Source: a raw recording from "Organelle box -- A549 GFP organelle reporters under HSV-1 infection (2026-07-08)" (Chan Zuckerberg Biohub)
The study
Live A549 human lung adenocarcinoma cells, each well carrying one GFP-tagged organelle marker, are left uninfected or infected with mCherry-tagged herpes simplex virus 1 at MOI 3 and imaged every 3 h on a spinning-disk confocal. The collection allows organelles, nuclei and cell shape to be compared with and without infection.

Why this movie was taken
It is one of 18 uninfected control fields for this marker (wells A3 and D3); 32 fields are infected. Nobody chose it for what it shows. Top left: GFP-TOMM70, mitochondrial outer membrane, a maximum projection that may not span the whole cell depth. Top right: label-free phase, one plane. Bottom left: the virus's mCherry channel, one plane; no virus was added here. Bottom right: Hoechst (DNA), one plane. Seven frames, 0 to 18 h after virus was added to the infected wells; 0.351 µm per pixel. Cells can move, divide or detach unseen between frames. Fluorescence is shown at fixed contrast with gamma 0.7, and the brightest parts can saturate. Bleaching, drift and focus are uncorrected. Fields of one well may overlap and are not independent replicates.

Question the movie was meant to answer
Without virus, what do the mitochondria, nuclei, cell shape and cell number do over 18 h, as a baseline for the infected wells?

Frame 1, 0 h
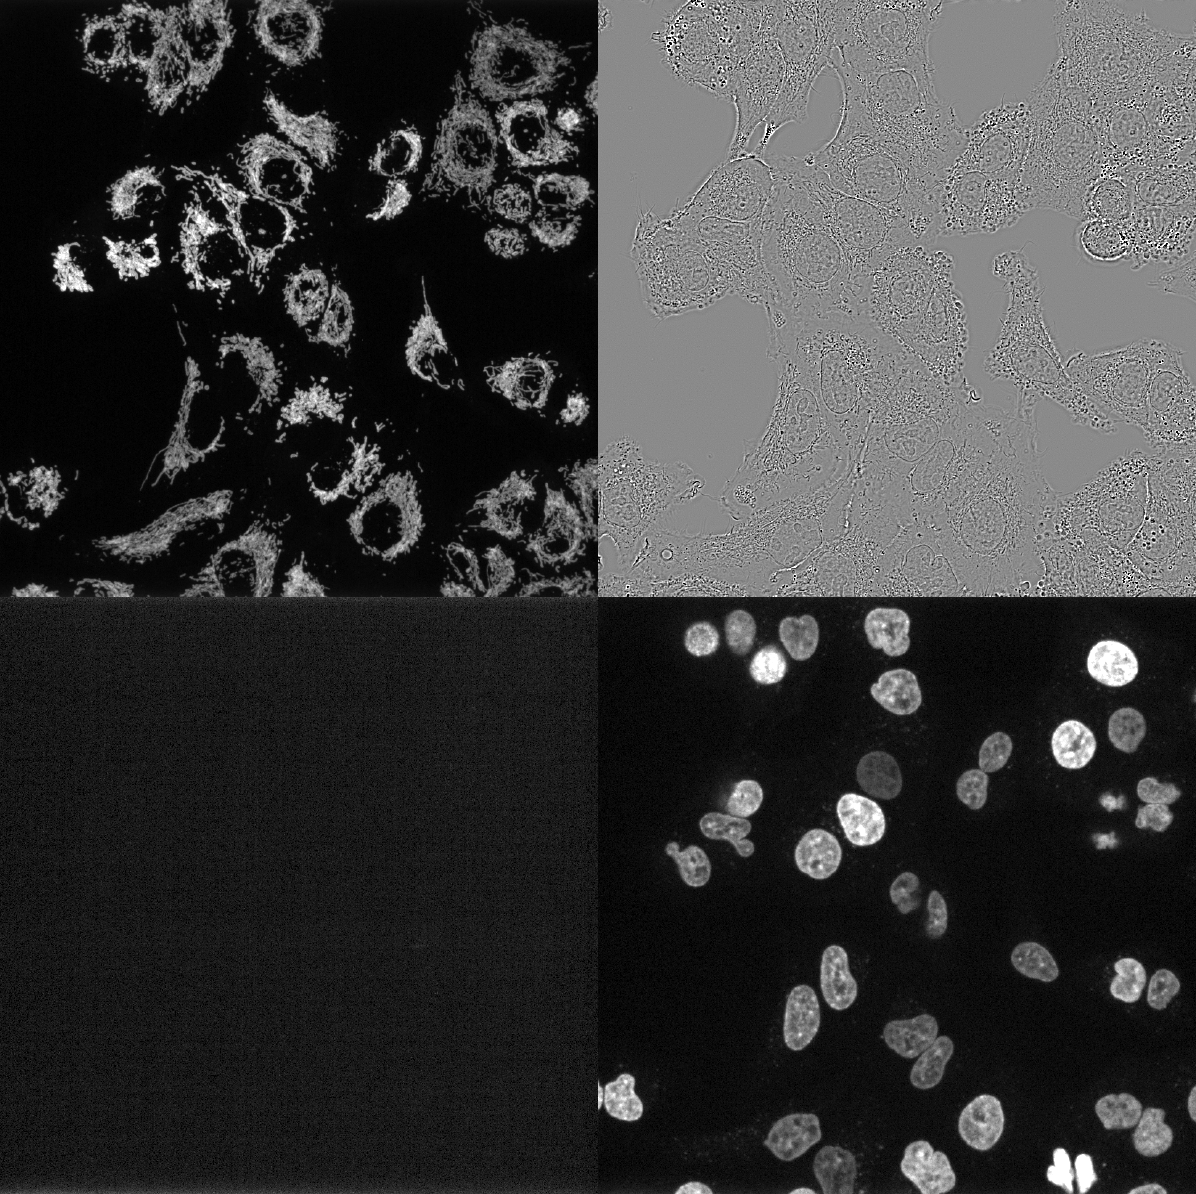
These A549 cells, an epithelial line from a lung adenocarcinoma, grow as spread, contacting patches with bare substrate between them, about a quarter of the field. Their mitochondria move along microtubules and continually fuse and divide, so network shape reflects metabolism, stress and cell-cycle stage. GFP-TOMM70, an outer-membrane import receptor, outlines them. HSV-1 replicates in the nucleus and in other work remodels chromatin, mitochondria and cell shape; this uninfected field tests how much those features change without virus. The mCherry channel holds only background, as expected.

The population looks attached and proliferating. Most cells gather mitochondria around the nucleus, often to one side. Networks differ between neighbours: long threads run along the axis of elongated cells, while others hold short, densely packed pieces, so heterogeneity is part of the baseline. Toward the upper right, a rounded pair in phase contains two small, condensed DNA masses, each with its own mitochondria: a cell in late division, already sharing out its organelles. At the lower right edge, two parallel DNA bodies are bright enough to saturate, but the cytoplasm around them is flat in phase and keeps threadlike mitochondria. A lobed interphase nucleus cut by the edge of the field therefore fits better than separating chromosomes. Several other interphase nuclei are lobed or carry a bud, irregularities common in cancer lines. Hoechst brightness varies widely, probably through DNA content, dye uptake and the single focal plane, so it cannot stage cells alone.

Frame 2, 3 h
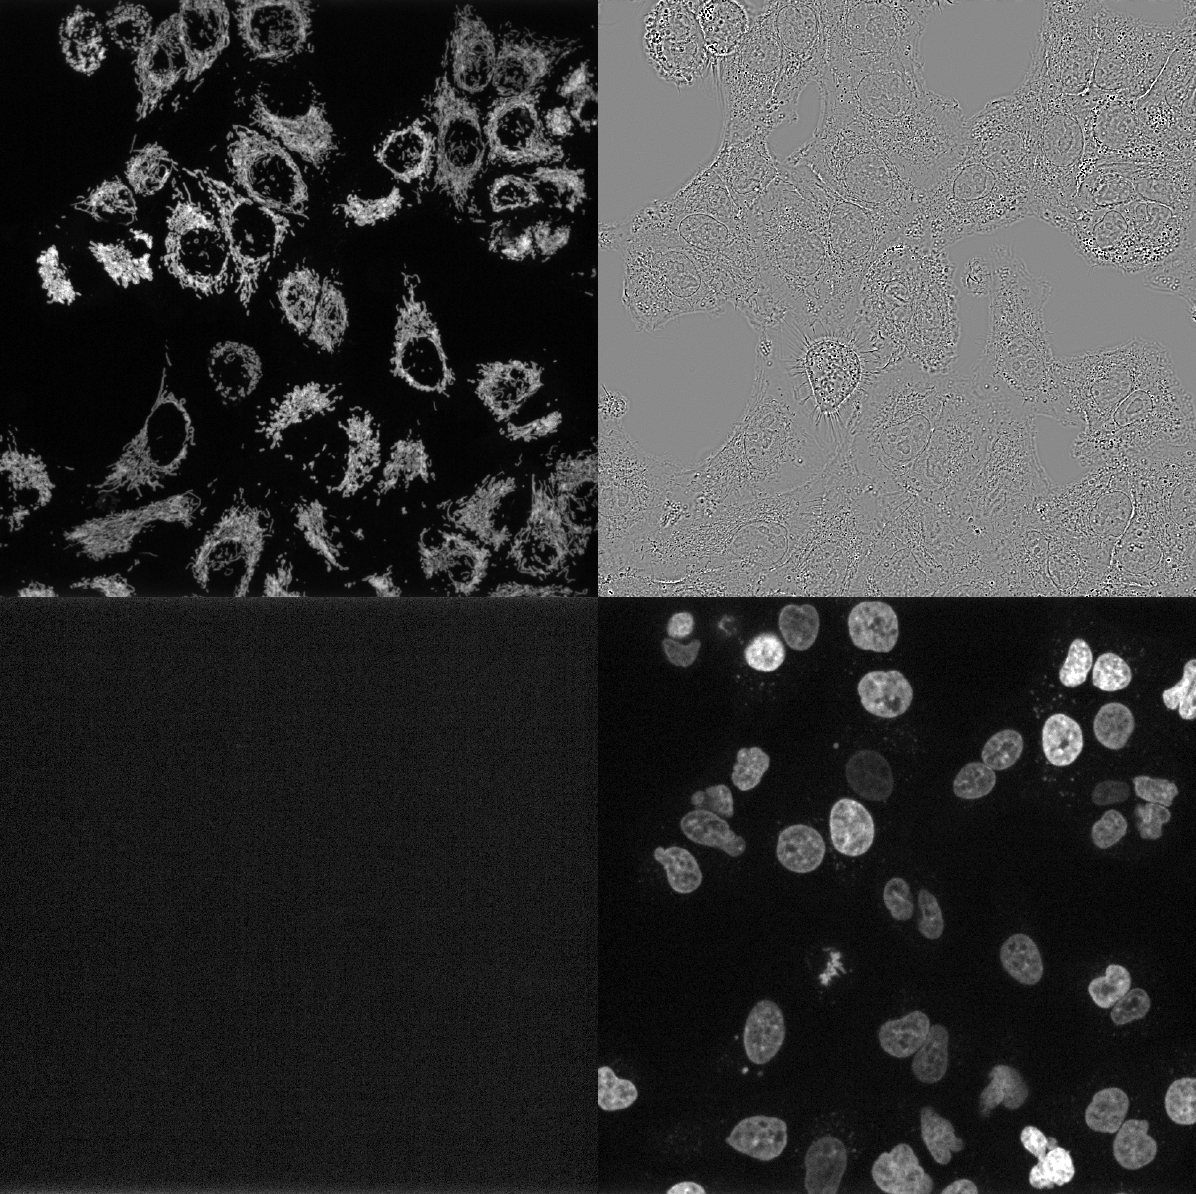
The uninfected population keeps cycling. Left of centre, an interphase cell with an elongated nucleus has entered mitosis: its chromosomes are condensed into a ragged plate-like mass, its body has rounded up on retraction fibres, and its one-sided mitochondrial cap has become a ring of short pieces around the chromosomes. In other cells, CDK1–cyclin B phosphorylates the fission protein DRP1 at this stage, which helps partition mitochondria [PMC7998912]; that probably applies here.

The late-division pair at upper right has flattened and rebuilt interphase nuclei. Above it, one large bright nucleus and its mitochondrial ring have given way to two smaller sets, probably an entire division between frames. A cell near the bottom may have done the same.

At the upper left edge, one cell has rounded on retraction fibres, with a faint ring of condensed DNA inside a shell of short mitochondrial pieces; prometaphase is likely, though death is not excluded. Its raised neighbour now holds two nuclei, each with mitochondria, where one was visible before, so it has probably just divided. The lower-right DNA bodies belong to one bright nucleus with several linked lobes, surrounded by an extended network in a flat cell. That fits a misshapen interphase nucleus better than recent mitosis. Rounding and mitochondrial fragmentation therefore occur without virus.

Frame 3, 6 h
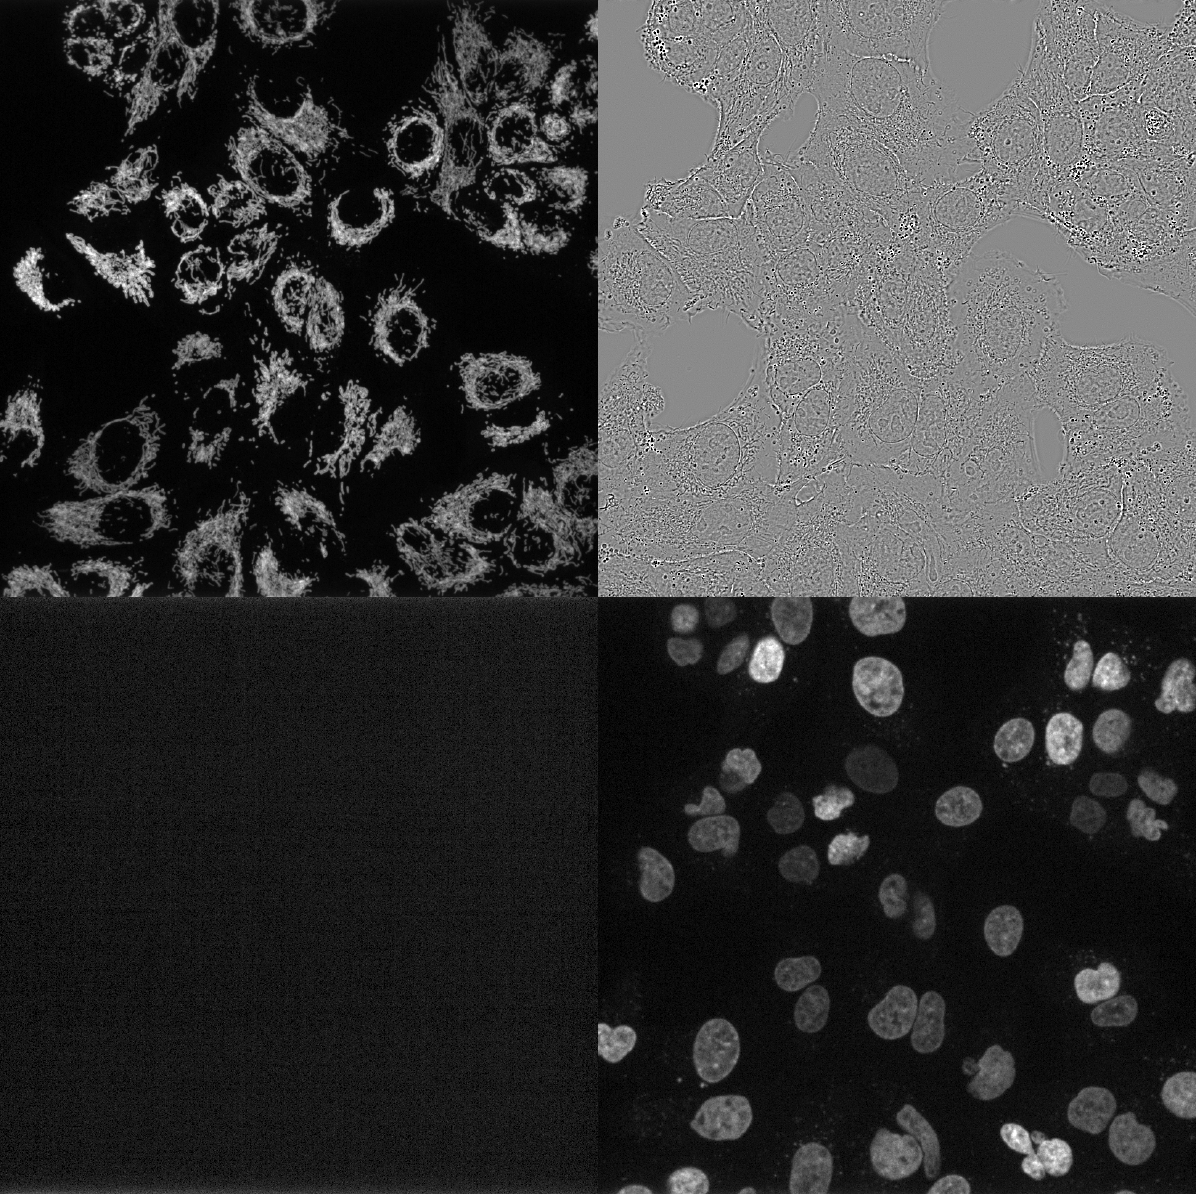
Several uninfected cells have completed division and are returning to interphase; no condensed chromosome plate is in focus in this frame. The prometaphase or metaphase cell left of centre has become two flattened cells with smooth, decondensed nuclei, and its ring of mitochondrial pieces is now split into clusters beside them. Above it, two large neighbouring nuclei have been replaced by four smaller ones, each with its own mitochondrial set, so both cells probably divided unseen. One pair is brighter and more crumpled, perhaps because it left mitosis more recently; the other is much dimmer than its probable parent, so Hoechst signal can fall sharply within one interval.

The rounded cell at the upper left has respread, and two interphase nuclei occupy the place of its faint condensed DNA. This favours division over death.

Mitochondria also follow cell shape: right of centre, a long mitochondrial tail has drawn into a perinuclear ring as its cell spread broadly, probably through microtubule reorganisation. The lower-right nucleus keeps the same bright, linked lobes, which favours a persistently misshapen or fragmented nucleus.

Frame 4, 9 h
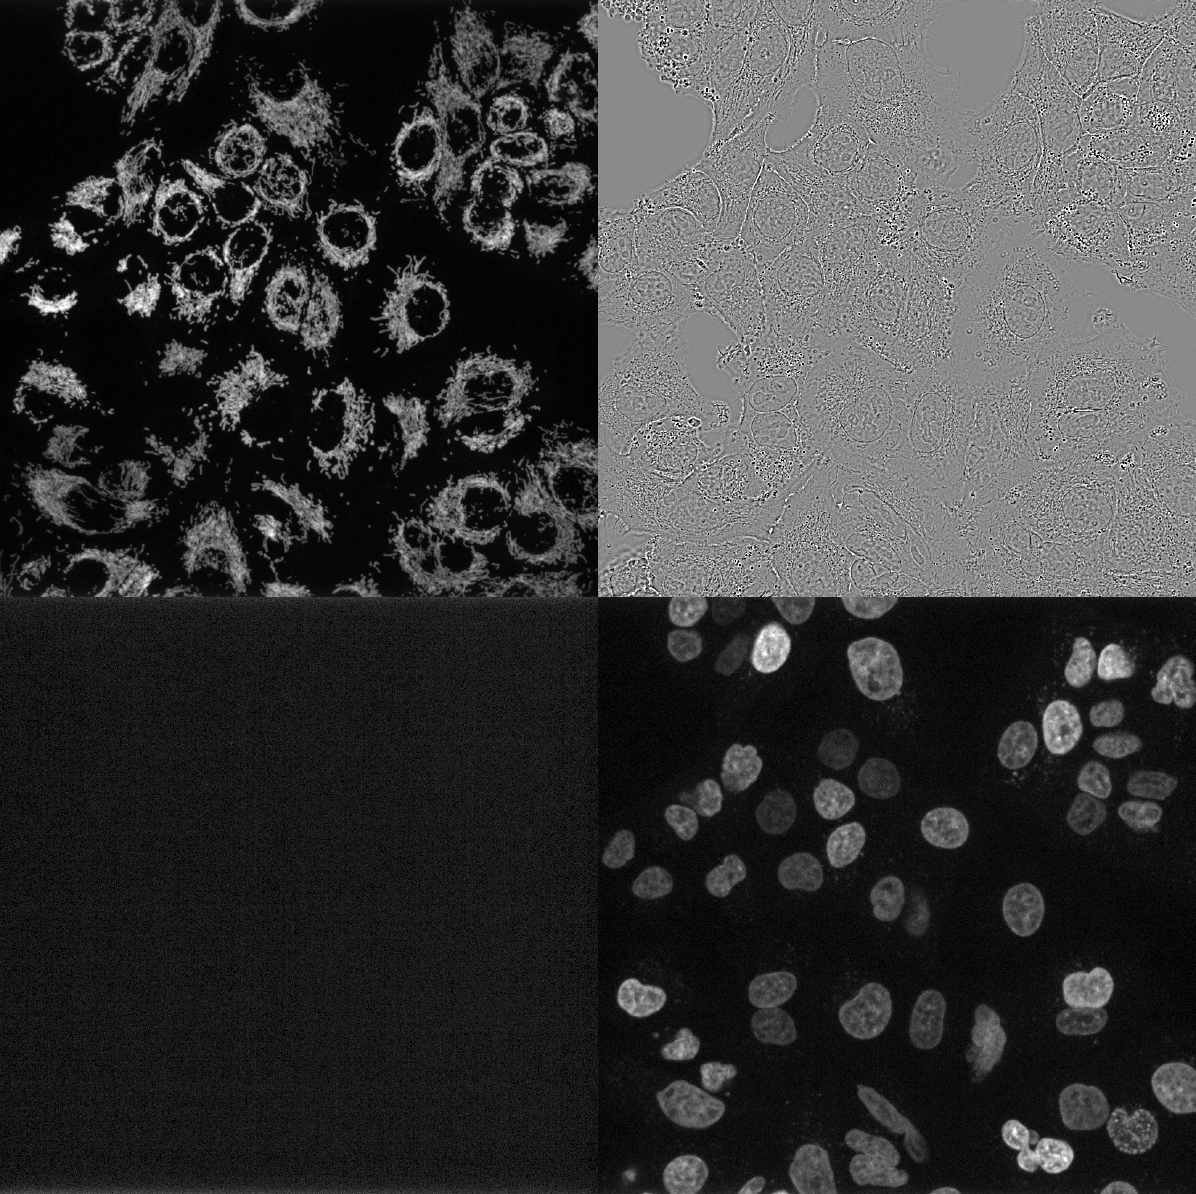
The uninfected cells keep dividing, out of step with one another, as expected of an unsynchronised population. At least four divisions probably happened unseen: in the upper centre, upper right, lower left and at the left edge, one nucleus and mitochondrial network have each become two. The left-edge daughters each hold just under half the Hoechst signal of the earlier nucleus. The lower-left daughters have small, crumpled nuclei, suggesting recent mitotic exit. In the lower-left corner a cell has rounded and lifted, with a small bright fleck of DNA in focus; mitosis is likely, but death is not excluded.

The pair that was crumpled at 6 h now has larger, smoother nuclei inside more open mitochondrial rings. Daughter cells therefore rebuild nuclear shape and spread mitochondria within about 3 h, probably through nuclear import, chromatin decondensation and microtubule-based transport.

A lower-right nucleus has acquired many fine bright chromatin foci while its mitochondrial network remains extended. Early chromosome condensation is possible, but stress or another chromatin state cannot be excluded. Its multilobed neighbour persists, consistent with a stable abnormality. Cells have also spread into several gaps, closing the small one right of centre. The mCherry channel remains at background, so none of this requires detectable virus.

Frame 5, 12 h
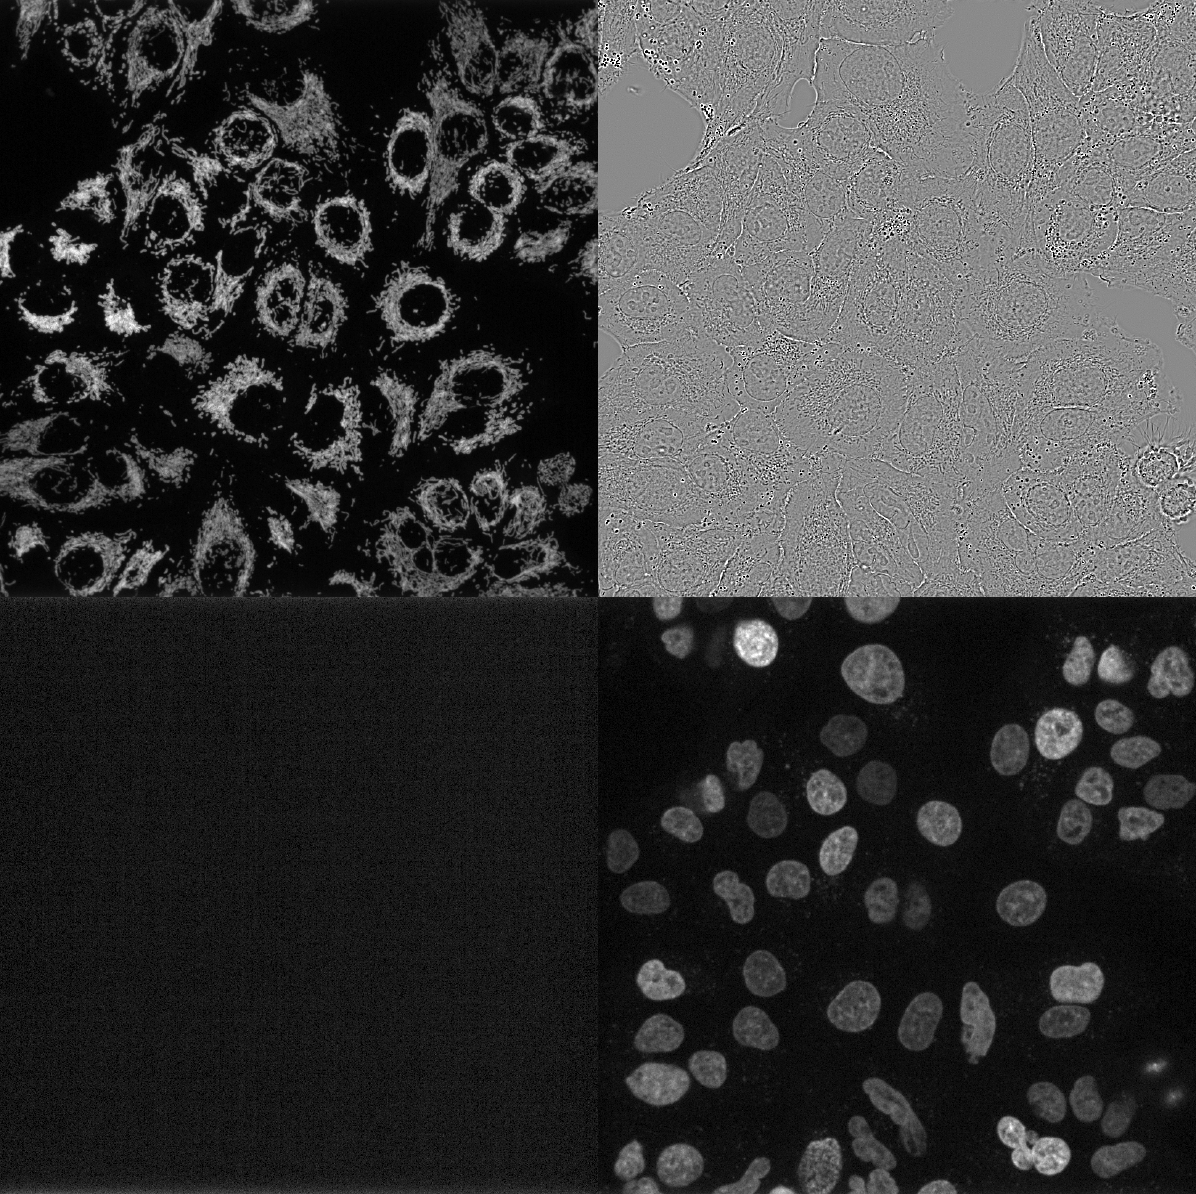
The uninfected cells keep dividing, and the lower-right cluster now supports the earlier suggestion of early chromosome condensation. The speckled nucleus and its larger neighbour have been replaced by four smaller nuclei with separate mitochondrial networks, so both cells probably divided between frames, although migration could contribute. Beside them, two rounded cells on retraction fibres each hold compact DNA and dense mitochondria. This pair, probably from the large nucleus previously at the edge, is in late division; its DNA looks faint and blurred, probably because rounded cells sit above the focal plane. At the bottom, another large nucleus has turned finely speckled while its mitochondria stay extended, so a second cell may be starting to condense its chromosomes. The rounded cell in the lower-left corner has given way to flat cells with interphase nuclei, favouring division.

The crumpled lower-left daughter nuclei are now larger and smoother, repeating the roughly 3 h recovery seen earlier. Right of centre, a one-sided mitochondrial brush has become a nearly even perinuclear ring in an interphase cell, showing that such redistribution needs no intervening division.

At the upper right, a round, granule-packed body about 10 µm across, with mitochondria but no DNA in focus, is gone; only blurred granules and scattered mitochondria remain. It was perhaps a cell fragment that lifted off or was cleared. Cells have spread over the left-central gap, but larger gaps remain. The multilobed nucleus persists, and mCherry stays at background.

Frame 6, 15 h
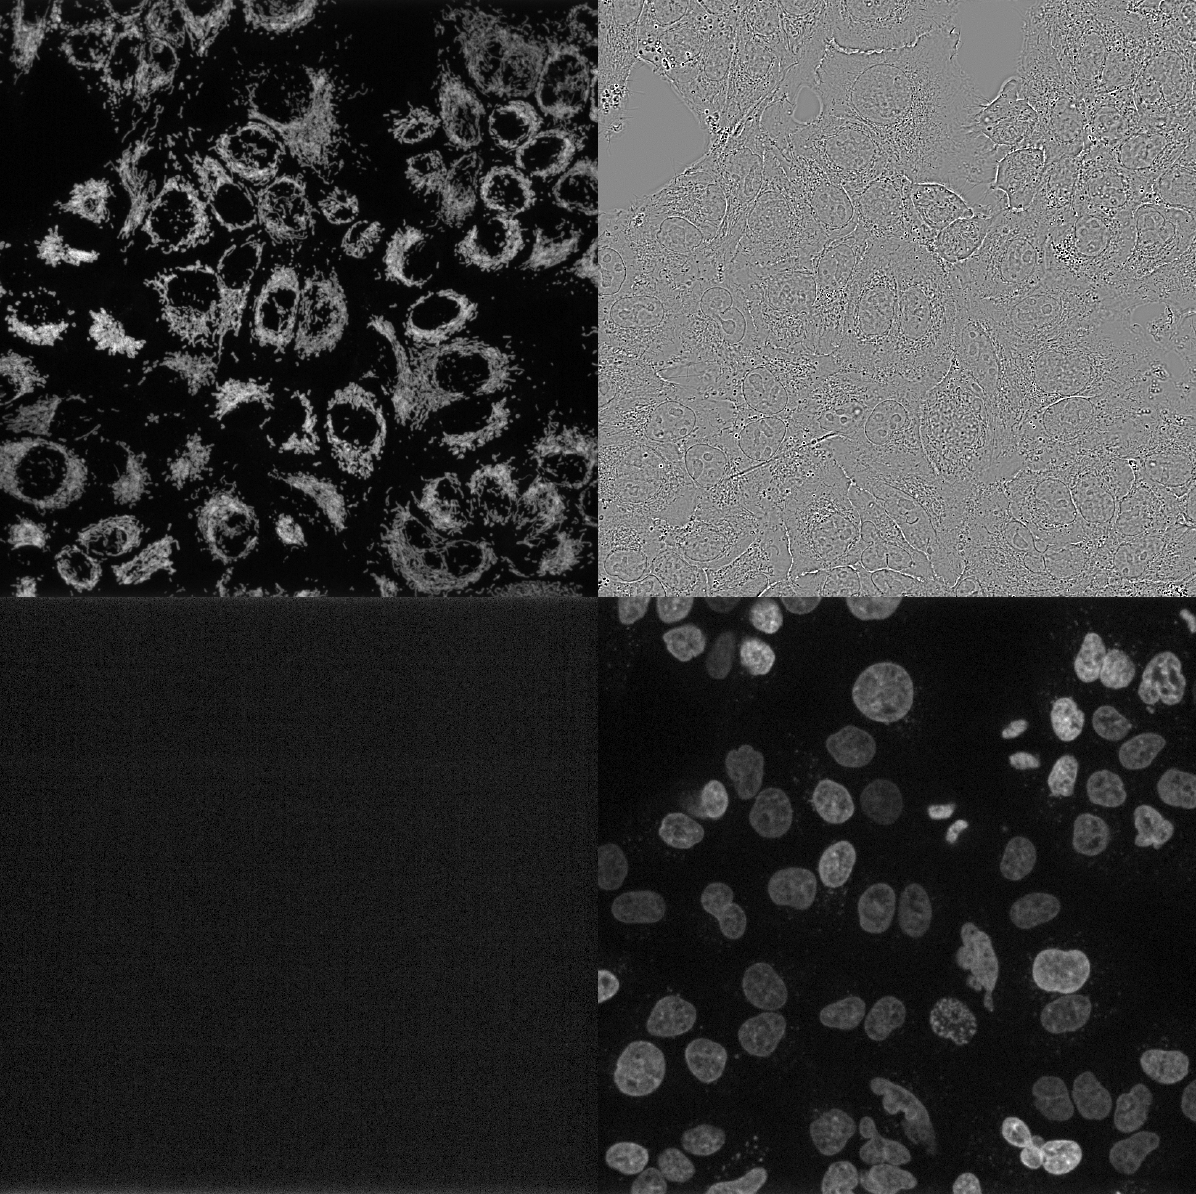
The uninfected cells keep dividing, and this interval catches several stages at once. Right of centre and farther up at the right, two single nuclei have each become a pair of small, bright DNA masses in compact neighbouring cells, which places both in late division. Each daughter already has its own share of mitochondria, extending the organelle partitioning seen earlier.

Six other nuclei, at the top, upper right, right of centre, lower centre, lower left and bottom, have probably divided unseen, as each is replaced by two. The one right of centre belonged to the cell whose mitochondria had just evened into a ring, and each successor holds half its Hoechst signal. The first two were bright and textured beforehand, and the bottom one finely speckled, consistent with replicated or condensing DNA, though brightness or texture alone cannot show that.

In the lower centre, another nucleus has condensed into discrete foci while its one-sided mitochondrial cap has become a ring. Prophase is likely, probably with microtubules reorganising.

The rounded pair at the lower right has flattened with interphase nuclei, confirming successful division. Daughters and spreading neighbours have nearly filled the right-hand gap, while the multilobed nucleus persists. The mCherry channel remains at background.

